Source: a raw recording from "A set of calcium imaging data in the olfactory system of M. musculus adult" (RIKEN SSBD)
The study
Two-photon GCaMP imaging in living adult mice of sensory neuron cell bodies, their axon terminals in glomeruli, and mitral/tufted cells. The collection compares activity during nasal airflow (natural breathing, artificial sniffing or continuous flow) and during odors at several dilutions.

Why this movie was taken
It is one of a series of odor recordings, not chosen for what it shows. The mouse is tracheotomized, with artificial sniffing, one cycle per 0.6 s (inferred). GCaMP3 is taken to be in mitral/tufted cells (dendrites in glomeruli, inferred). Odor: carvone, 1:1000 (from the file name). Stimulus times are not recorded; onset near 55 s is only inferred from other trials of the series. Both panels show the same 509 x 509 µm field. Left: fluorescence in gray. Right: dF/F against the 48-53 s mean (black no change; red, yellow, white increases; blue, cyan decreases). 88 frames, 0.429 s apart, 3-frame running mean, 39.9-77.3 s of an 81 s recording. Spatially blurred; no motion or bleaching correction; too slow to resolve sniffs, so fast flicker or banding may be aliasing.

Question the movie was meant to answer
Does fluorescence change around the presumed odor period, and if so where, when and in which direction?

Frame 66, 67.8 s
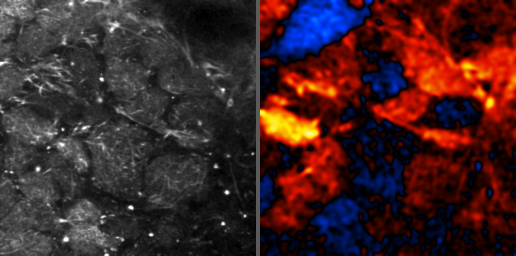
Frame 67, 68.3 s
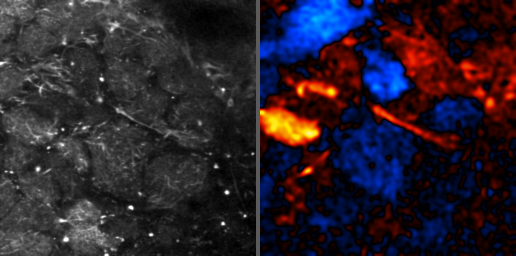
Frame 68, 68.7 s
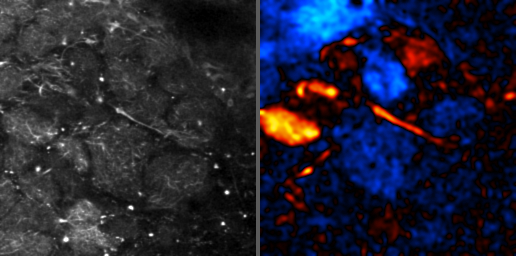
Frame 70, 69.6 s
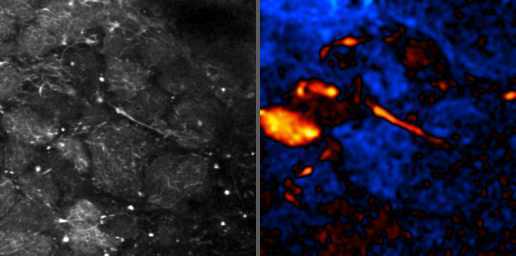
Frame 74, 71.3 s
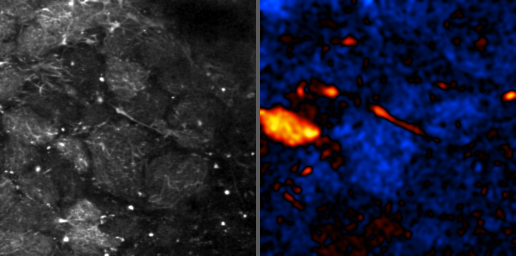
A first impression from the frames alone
A single long process gains calcium as the network's excitation collapses, then loses it from one end. Seen: the process brightens from 67.8 s, reaches about 53% above reference by 69.6 s while the tufts beside it go below reference, and fades over several seconds. The raised stretch first reaches the strip, then shortens toward the end nearest the rounded glomerulus (69.6-73.0 s). The notes report the brightening but not this shortening. Inference: it may be a dendrite excited or disinhibited at odor offset, and the shortening may reflect graded calcium clearance or a source at one end. Its gain while the joined strip empties suggests that it belongs to a different cell from most of the strip's tufts. Timing repeats in other carvone trials, according to the notes.

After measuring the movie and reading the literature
A thin nerve process lights up after odor
In three of three recordings, when most of the mouse's smell centre goes quiet, apparently because the smell stops, one thin nerve process brightens for several seconds; whether it truly fades from one end is less certain.

The tests that would settle cause were not possible: there is no valve record, no varied odor duration, no no-odor trial, no inert label and no z-stack. What is seen is one process that brightens in three of three carvone trials from one field.

When the carvone response ends, most excited glomeruli lose their signal within about a second. A thin process between two glomeruli does the opposite. It is only weakly active during odor, then roughly doubles in brightness in the main movie and fades over about five seconds. The peak is 37-51 baseline SD, with nothing comparable in about 15 s before odor. Lateral movement is at most 0.3 pixel. Three reference puncta stay flat or slightly dim, while one on the edge of a dimming glomerulus darkens by 22-28%.

The rise follows the collapse of field activity. In trial 9 both come about 0.45 s earlier than in trial 8, but odor onset also comes about 0.30 s earlier, so a fixed delay after onset is not excluded. An offset response is the likely reading, not a shown one.

The process is not the only such element. An arc, two hook ends and a bead also peak late at the same places in three of three trials. Single-trial thresholding also yields small false components before odor, so recurrence is what counts.

The shortening toward the thick end is less secure. All parts rise together within the time resolution. A uniform fade of a brighter thick end would already look like shortening. The observed length falls faster than this at first, then is longer than predicted. The thick end retains more of its peak than the middle beyond noise in three of three trials with three backgrounds, but in only one of three with a distant background ring. Slower clearance in a wider compartment is plausible; threshold and neuropil effects are an equal rival.

Release from odor-driven inhibition would fit, but the process was not seen below reference during odor. An airflow response at the valve remains possible, and its cell of origin is untraced.

Odor-offset responses are known in juxtaglomerular neurons, where varied duration proved the link (PMC3578271), and in mitral/tufted dendrites pooled by glomerulus (PMC13066794). The source paper was not found. What remains is a repeatable example at the scale of one process, a new case of a known kind.

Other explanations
1. Late response at a fixed delay after odor onset: about 10%; odor duration was the same and the timing test does not separate it.
2. Shortening from a threshold on an amplitude gradient plus falling neuropil background: about 50% that this is all; uniform decay already predicts strong shortening and far-background tests are null in 2/3.
3. Response to airflow or pressure change at the valve: about 20%; no flow record.
4. Release from inhibition or rebound versus direct excitation at offset: unresolved.
5. Same cell as strip tufts with local compartment activity: about 25%; junction net +16 during odor and +14 after offset; untraced.
6. Movement or focus change: about 3%; shift at most 0.3 px, seconds-long decay, 3/3 repeats. Axial shift was not directly measured and punctum p2 darkened.

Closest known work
Nearest: PMC3578271 (opened): juxtaglomerular neurons in vivo, 3% of responding cells OFF; varied odor duration proved offset locking; 4/7 inhibited neurons showed rebound firing. Same: offset calcium rise beside glomeruli. Differs: cell bodies, synthetic dyes, no profile along a process.
PMC13066794 (opened in passages): mitral/tufted dendrite GCaMP6f, ON and OFF glomerular ensembles anticorrelated, release of inhibition proposed. Same: M/T dendrites, offset. Differs: awake, pooled per glomerulus.
PMC4219419 (opened in passages): occasional mitral off-responses, rare in glomerular interneurons.
PMC3610170 (opened in passages): apparent offset responses can come from sniff bursts in awake mice; sniffing here is artificial (inferred).
PMC6397952 (opened in passages): M/T cells coding concentration changes, including decrements (abstract).
PMC8059884 (opened in passages): glutamate drive; no matching offset rebound in passages read.
PMC5719977 (keyword search only, no match).
Left as new: only the offset signal along one fine process, with uncertain graded fading.

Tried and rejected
Travelling onset: not resolvable; half-rises within 0.2 s between segments, less than a frame (0.43 s) and the 3-frame mean. Exponential fits: several offsets hit their bound, so unreliable; ratios used. Trial-9 timing as proof of offset locking: withdrawn after a check. 'Clearly slower at one end with every background': withdrawn after a check. Uniqueness of the process: rejected, with the false-positive caveat from a check. Colour-map inversion used only qualitatively.
Could processing have produced it? The 3-frame mean smears onset by about 0.4 s and hides order between segments but cannot make a seconds-long rise. The 4 µm blur, unsubtracted offset and colour threshold affect the dF/F panel and exaggerate shortening; the rise itself is in the gray panel. I linearised the gray panel assuming its stated gamma, with unknown black level, so absolute dF/F is approximate. A single optical plane may hide out-of-plane parts. The excerpt ends at 77.3 s.

